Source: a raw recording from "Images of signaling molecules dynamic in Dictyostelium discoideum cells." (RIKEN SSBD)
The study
The authors use confocal time-lapses of starved Dictyostelium amoebae to compare where and when two chemotaxis signals, soluble guanylyl cyclase (sGC, which makes cGMP) and the lipid PIP3, appear at the cell membrane. Cells migrate spontaneously or receive the chemoattractant cAMP as a gradient, a uniform step or brief pulses.

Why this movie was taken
It shows the wild-type enzyme; a companion movie shows a catalytically dead version (Asp1106Ala) under the same step. Cells starved 5-7 h lack both guanylyl cyclase genes (gc-null, AX3 background) and express full-length sGC-GFP (grey; brightness shows where the tagged protein is, not cGMP). They were pretreated with 4 mM caffeine to block their own cAMP production. A sustained, uniform 100 nM cAMP step is given during recording; its time is not logged, and is inferred as about 30-33 s (frames 11-12). Single panel, single confocal plane, 31 frames 3 s apart, 0-90 s, 0.254 µm per pixel (field about 163 µm wide). Lightly smoothed, fixed contrast (gamma 0.7), no bleach or drift correction. Expression differs between cells, and anything outside the plane is not seen.

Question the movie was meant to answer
Does the distribution of wild-type sGC-GFP within cells change after a uniform cAMP step, and if so when, where and for how long?

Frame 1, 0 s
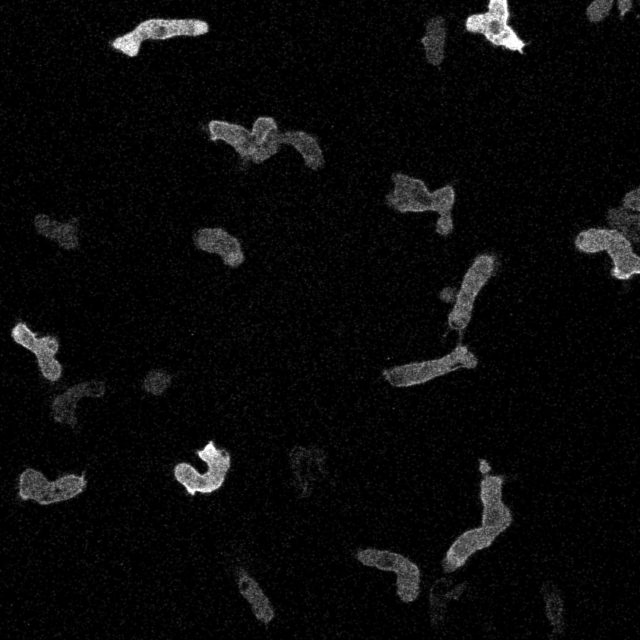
These starved *Dictyostelium* amoebae are built to follow cAMP, their aggregation signal. From other work, cAMP binds the receptor cAR1, which activates G proteins and Ras, and within seconds guanylyl cyclases make a short burst of cGMP. Through the cGMP-binding protein GbpC, this promotes myosin II assembly in the cortex. sGC is called soluble, but it shuttles between the cytosol and the actin-rich cortex. Here sGC-GFP is the cells' only guanylyl cyclase, and caffeine suppresses their own cAMP relay, so the coming uniform step should be the dominant cue. Because that step has no direction, it tests whether receptor activation alone moves the enzyme to the membrane.

Before the step, most sGC-GFP lies in the cytosol, filling the cell bodies except for dark round spaces, probably nuclei or vacuoles. A smaller pool already lines the cortex as a thin rim in many cells, and is stronger at some ends and pointed projections, as in the bright C-shaped cell. Those patches may mark spontaneously active protrusions, though thin or folded edges could also look bright. Many cells are elongated or bent, as expected of polarised, motile cells, but one frame cannot show which end leads. Overall brightness differs between cells with expression, so the useful measure is rim against cytosol within each cell.

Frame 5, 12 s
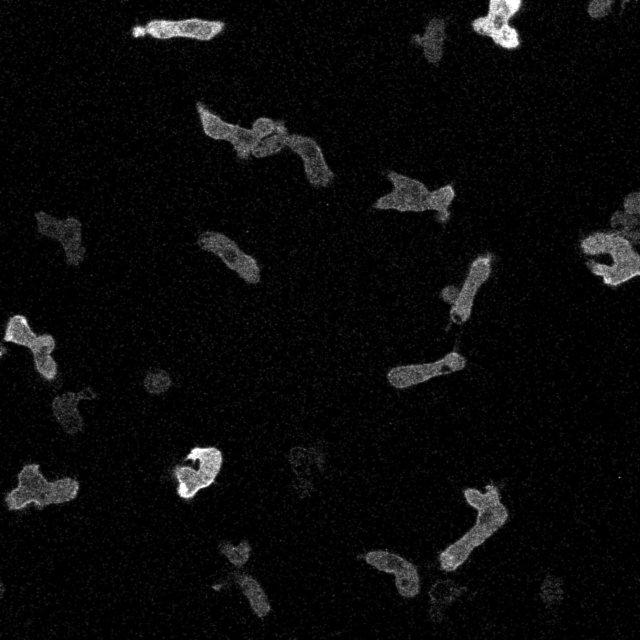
The cells are crawling and reshaping without an imposed cue, and sGC-GFP shows no shared, field-wide move to the membrane. Most of it stays cytosolic, so these frames are the baseline for the step. Protrusion is probably driven by spontaneous Ras and actin activity, which caffeine need not stop. The C-shaped cell brings its two arms together, its three-lobed neighbour widens one end, and another cell lengthens by several micrometres at one end while the other barely moves.

Local sGC-GFP enrichment does accompany some of this, such as the brighter rim on the widening end of the three-lobed cell. That fits local recruitment to active cortex, though edge thickness could contribute. Bright ends are not reliably fronts, however: the bright elongated cell near the top advances at one end while its bright, once broad opposite end shrinks to a small knob. This qualifies my earlier suggestion that bright patches mark protrusions, since some may be retracting cortex.

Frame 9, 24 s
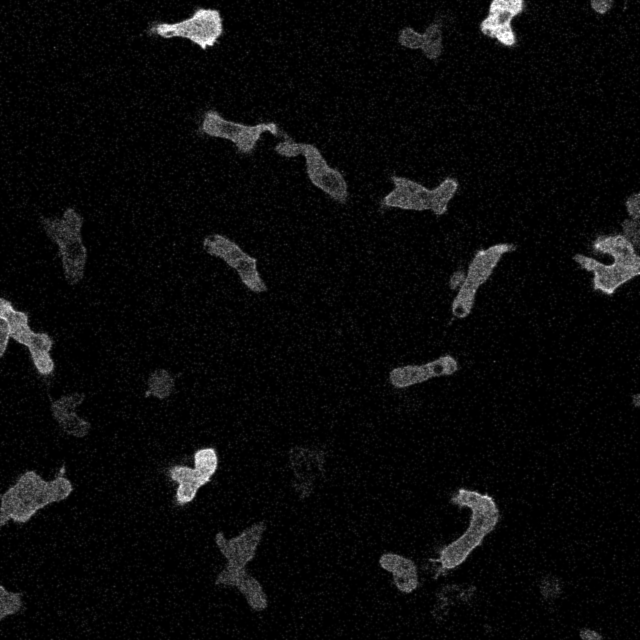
The cells are still in their spontaneous state, with no shared move of sGC-GFP to the membrane. The enzyme continues to fill the cytosol, with local rim patches that change from cell to cell, so this remains baseline.

The patches turn over within seconds. In the formerly C-shaped cell, the tip of the upper arm and the lower end were strongly rimmed at 12 s. The upper arm then pulls in, leaving a Y shape, and that enrichment largely fades by 24 s while the cytosol stays bright. The enzyme has probably been released from cortex as its actin was remodelled, though a shift out of the plane could contribute.

The bright cell near the top draws in its knobbed rear and spreads its opposite end from about 5 to 10 µm wide, as if polarised for crawling. The elongated cell at right sends out a tapered, several-micrometre protrusion with a bright edge. Such uncoordinated patches set the bar: a cAMP response must be synchronous across cells and cover more of each cortex.

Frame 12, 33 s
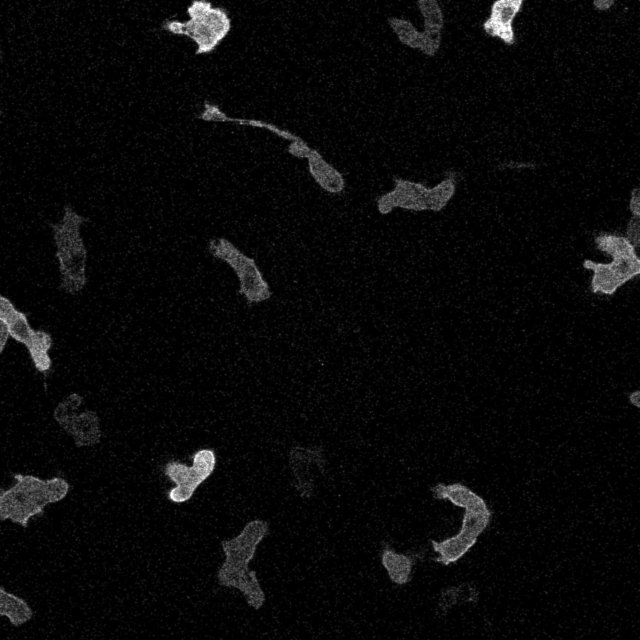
The cAMP step has probably just arrived, and recruitment of sGC-GFP to the cortex has barely begun. Through 30 s the balance between rim and cytosol stays flat. At 33 s the rim rises and the cytosol falls by about 7% in 12 of 14 tracked cells, most plainly as a sharper edge on the curved cell at lower right. No cell yet has the strong, even rim a full response would give, and a small focus shift could contribute.

Between 30 and 33 s, the elongated cell with the tapered protrusion, the rod-shaped cell below it and several dim cells vanish. Crawling is far too slow for this; liquid flow from the addition probably lifted loosely attached cells away, though loss from the focal plane is possible. In the upper left, a cell body disappears too, leaving a small anchored end and a thin thread of about 20 µm running to its neighbour. The part of the thread nearest the neighbour is not new: by 27-30 s the cell already reached it with a thin process about 10 µm long. The body was probably lifted out of the plane while its adhesive contacts held. This supports a 30-33 s step, although flow does not prove that cAMP has reached every cell.

Spontaneous patches persist beneath this. The Y-shaped cell's lower lobe had already brightened by 27 s, and the bright top cell was already broadening its front.

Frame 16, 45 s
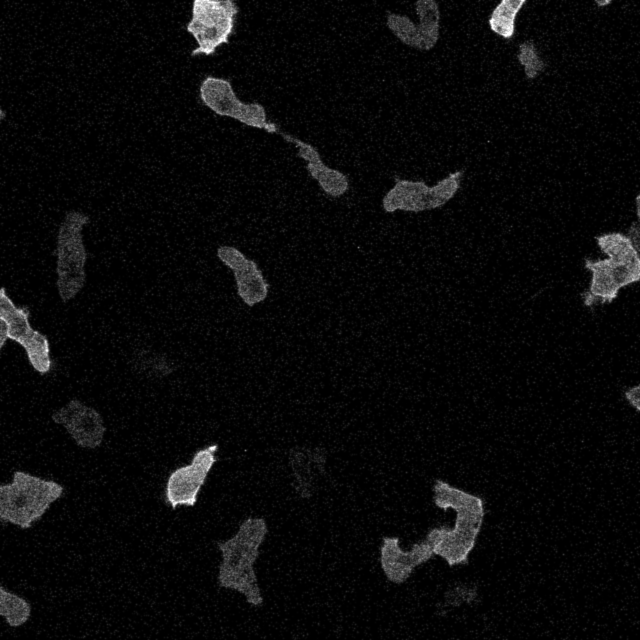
Nearly all clearly expressing cells now recruit sGC-GFP to the cortex together, turning the faint start at 33 s into a full synchronous response. By 36 s, near-continuous rims outline the Y-shaped cell, the curved cell at lower right, the pair at the left edge and the lobed cell at the right, while their cytosol falls to about 70-75% of its earlier level. The rims stay strong at 39 s, weaken by 42 s, and by 45 s the cytosol has recovered to about 90%, leaving patchier rims. This reciprocal exchange indicates relocation rather than bleaching. The dimmest cells show it only faintly.

Uniform receptor activation probably drives F-actin assembly around the whole cortex, giving sGC binding sites; in other work its N-terminus brings it to the whole membrane after uniform cAMP (PMC10933043) and binds cortical F-actin (PMC11988041). Release while cAMP should persist suggests adaptation or negative feedback. The Y-shaped cell also merges its lobes into a smoother, bean-like body, then grows pointed corners by 45 s.

The upper-left cell body is back by 36 s, so it was displaced or out of plane, not swept away. The small cell beside the curved one shows a broad arm toward it at 36 s, where only a faint blur lay before; this is too sudden for growth, so the arm probably settled into the plane.

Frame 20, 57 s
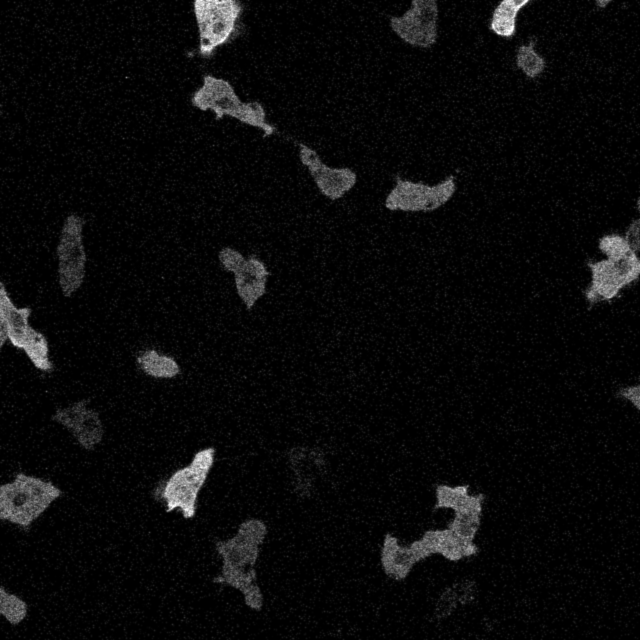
SGC-GFP completes its return to the cytosol: in the typical cell the rim is back at its earlier level by 48-51 s, about 15-20 s after the inferred step. The bean-shaped cell and the pair at the left edge still have visible rims at 45-48 s. These weaken by 51 s, and by 57 s the cytosol nearly matches the edge, leaving only local patches. The cytosol ends slightly brighter than before the step, so bleaching does not explain the loss.

The cAMP was meant to persist, so the cells probably shut recruitment off themselves. Upstream adaptation of Ras could contribute but may not suffice: in the companion movie most cells with the catalytically dead enzyme, in the same background, keep raised cortical sGC long after the wild-type enzyme has left. The cGMP made by sGC therefore probably feeds back on its own recruitment; in other work cGMP acts through GbpC to destabilise the F-actin that holds sGC (PMC10933043). Degradation of cAMP by secreted phosphodiesterase is a less likely cause over so short a time.

The cells now change shape unevenly. The bean-shaped cell pushes out blunt projections at its lower end, the upper-left cell becomes jagged, and the V-shaped cell at the top merges its arms. In other work a second phase of actin assembly, about 20-25 s after the stimulus, accompanies pseudopod extension (PMC3795335), and this may be its start, without a second shared sGC rim so far. A cell coming into focus near the left pair, first as a faint blur at 45 s and probably settling, shows mainly cytosolic enzyme.

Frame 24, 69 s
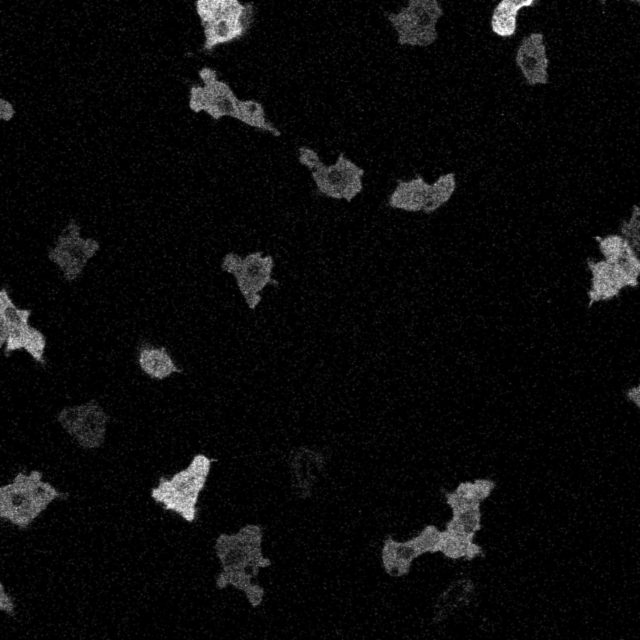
SGC-GFP stays mainly cytosolic while many of the cells enter a new phase of protrusion, so the cells are still active although the shared recruitment has ended. By 69 s the dim spindle-shaped cell above the left pair has shortened from about 21 to 16 µm and broadened into a star with several lobes. Angular or blunt projections also appear on cells at the top and in the centre. This spread across cells supports my earlier suggestion of a second, patchier actin phase, probably driven by local Ras and PI3K activity, which this marker does not report. The small oval cell that settled earlier changes less: it widens slightly and puts out a short, pointed process at one end, so the response varies.

In the bright, formerly bean-shaped cell, sGC-GFP brightens briefly at projection tips and edges around 60 s. The gaps then fill to give a triangle with a nearly even interior by 69 s. Enrichment at new projections is therefore local and short-lived. No second shared rim appears, so the brake on global recruitment, probably cGMP feedback together with adaptation, still holds.

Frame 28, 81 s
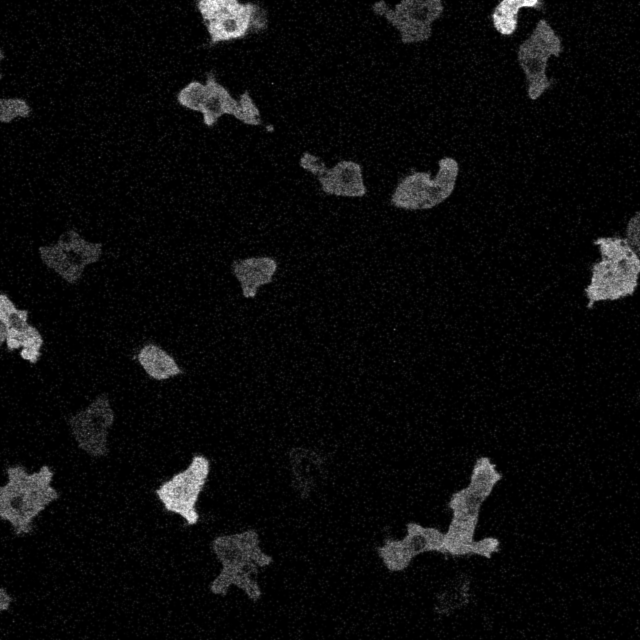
SGC-GFP remains mainly cytosolic, about 50 s after the inferred step, while several cells shift from scattered projections to extension along one or two directions. They are probably regaining polarity as local Ras and actin activity concentrates at fewer sites, although this marker reports neither directly.

The upright cell in the lower-right cluster extends its upper end by about 6 µm and a foot at its base by about 4 µm. Its dark, probably nuclear region shifts the same way as the upper end, so the cell body follows. Tips are modestly brighter, consistent with local sGC recruitment, though thickness could contribute. The upper-left cell advances its blunt end, which gains a clear rim by 81 s, while its tapered tail retracts and leaves a small bead, probably still attached to the substrate.

Recovery is not uniform. The dim cell near the top right lengthens from about 14 to 21 µm, the central cell withdraws its projections, and the lowest cell sharpens into a four-armed shape.

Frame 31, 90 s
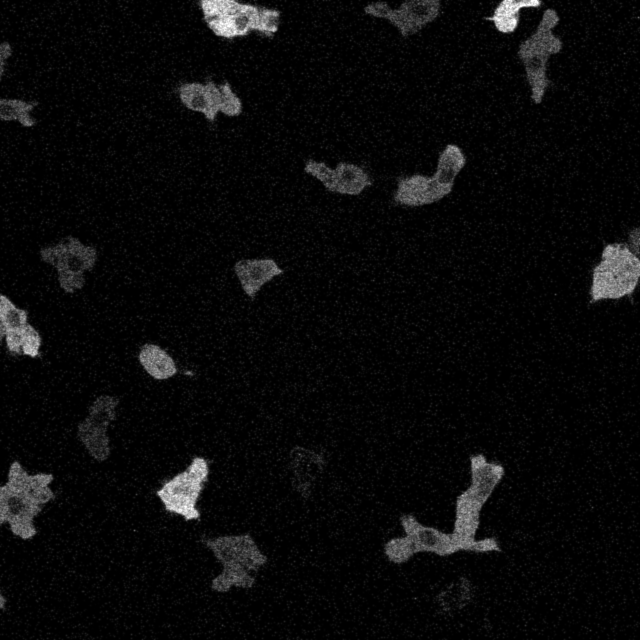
SGC-GFP stays mainly cytosolic to the end, about 60 s after the inferred step, while several cells consolidate fewer extensions and pull in others. Polarity is partly returning, although rounded and many-lobed cells remain.

The curved cell right of centre pushes its upper arm out by about 3 µm, and its dark, probably nuclear region moves into that arm, so the body is following. The central cell brightens at one corner at 84-87 s, then draws it into a point by 90 s, consistent with brief sGC recruitment to protruding cortex. The bright triangular cell shows a thin, curved process several micrometres long at 84 s that is shorter at 87 s and gone by 90 s; it was probably a filopod or a retraction fibre. The upper-left cell mostly shortens, withdrawing its tail by about 5 µm while its blunt end stalls, probably through myosin contraction. The lowest cell loses its sharp arms.

Overall, wild-type sGC makes one shared cortical visit, strongest around 36-39 s, back near its earlier level by 48-51 s and over in all clear cells by about 57 s; later enrichment is local. In the companion movie the catalytically dead enzyme also goes to the cortex but mostly stays enriched there, so catalysis is probably needed less for arrival than for the prompt return. Both movies report enzyme position, not cGMP.

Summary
Starved *Dictyostelium* detect cAMP through receptors that, in other work, activate Ras, F-actin assembly and guanylyl cyclase. sGC moves between cytosol and cortex. From 0 to 30 s the cells crawl without an imposed cue, with sGC-GFP mostly cytosolic and brief, uncoordinated patches on individual cortices. At 30-33 s several cells vanish and a neighbour is displaced, probably by flow from the cAMP addition, and cortical recruitment faintly begins. By 36 s nearly all clearly expressing cells carry near-continuous sGC rims while their cytosol falls to about 70-75% of its earlier level, so the enzyme relocates. Rims remain strong at 39 s, weaken from 42 s, and by 45 s the cytosol has largely refilled. The typical cell is back at its earlier balance by 48-51 s, and the shared response is over in all clear cells by 57 s. Cells then push out scattered projections, clearest at 60-69 s, before several favour one or two directions by 81-90 s. sGC-GFP stays mainly cytosolic throughout this phase although cAMP should persist. Because the catalytically dead enzyme mostly stays enriched at the cortex in the companion movie, the return probably needs cGMP feedback as well as any upstream adaptation.

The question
Yes. Wild-type sGC-GFP moves from cytosol to most of the visible cortex soon after the inferred step, then returns although cAMP should persist. The 33 s frame shows only a faint beginning, 36-39 s show the peak, 42-51 s the decline, and 57 s the recovery. The clear response therefore lasts about 12-18 s, longer in a few cells, and no second shared rim appears by 90 s.

The movie answers where and for how long clearly, but when only partly, because the step is unlogged and frames are 3 s apart. Dim cells are hard to judge. Without a buffer-only control, this movie alone cannot exclude a contribution from flow. It reports position, not cGMP.

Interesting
1. The enzyme's own product may end its cortical visit. In the companion movie the dead enzyme reaches the cortex at the same time, but most cells keep a raised rim to 150 s, whereas the wild type is back by 48-51 s. In other work cGMP acts through GbpC to destabilise the F-actin that sGC needs (PMC10933043). Confidence is moderate: one recording each, with differently shaped cells. Test GbpC-null cells, matched expression and F-actin co-imaging.

2. Flow may itself stimulate the cells. Several disappear at 30-33 s, just as recruitment starts, and in other work brief shear activates *Dictyostelium* Ras and actin (PMC8415421). Yet the companion movie shows recruitment at 36 s with almost no cells displaced, so cAMP remains the likelier cause and confidence in a flow contribution is low. Test buffer-only addition, receptor-null cells, and cAMP uncaging without flow.

3. Protrusion and shared sGC recruitment separate in time. Many cells become star-shaped or lobed around 69 s with mainly cytosolic sGC. Later protrusions may use actin structures that bind sGC poorly, or sites too small to resolve. I am confident about the separation, less so about its cause. Co-image F-actin, active Ras and PIP3, and test an sGC lacking its actin-binding region.

4. Before the step, sGC is bright at both advancing and shrinking ends, as in the bright top cell at 0-24 s. It may mark cortical remodelling rather than fronts alone. Confidence is moderate because edge thickness could mislead. Measure sGC against a cytosolic volume marker and F-actin, alongside edge speed, in three dimensions.

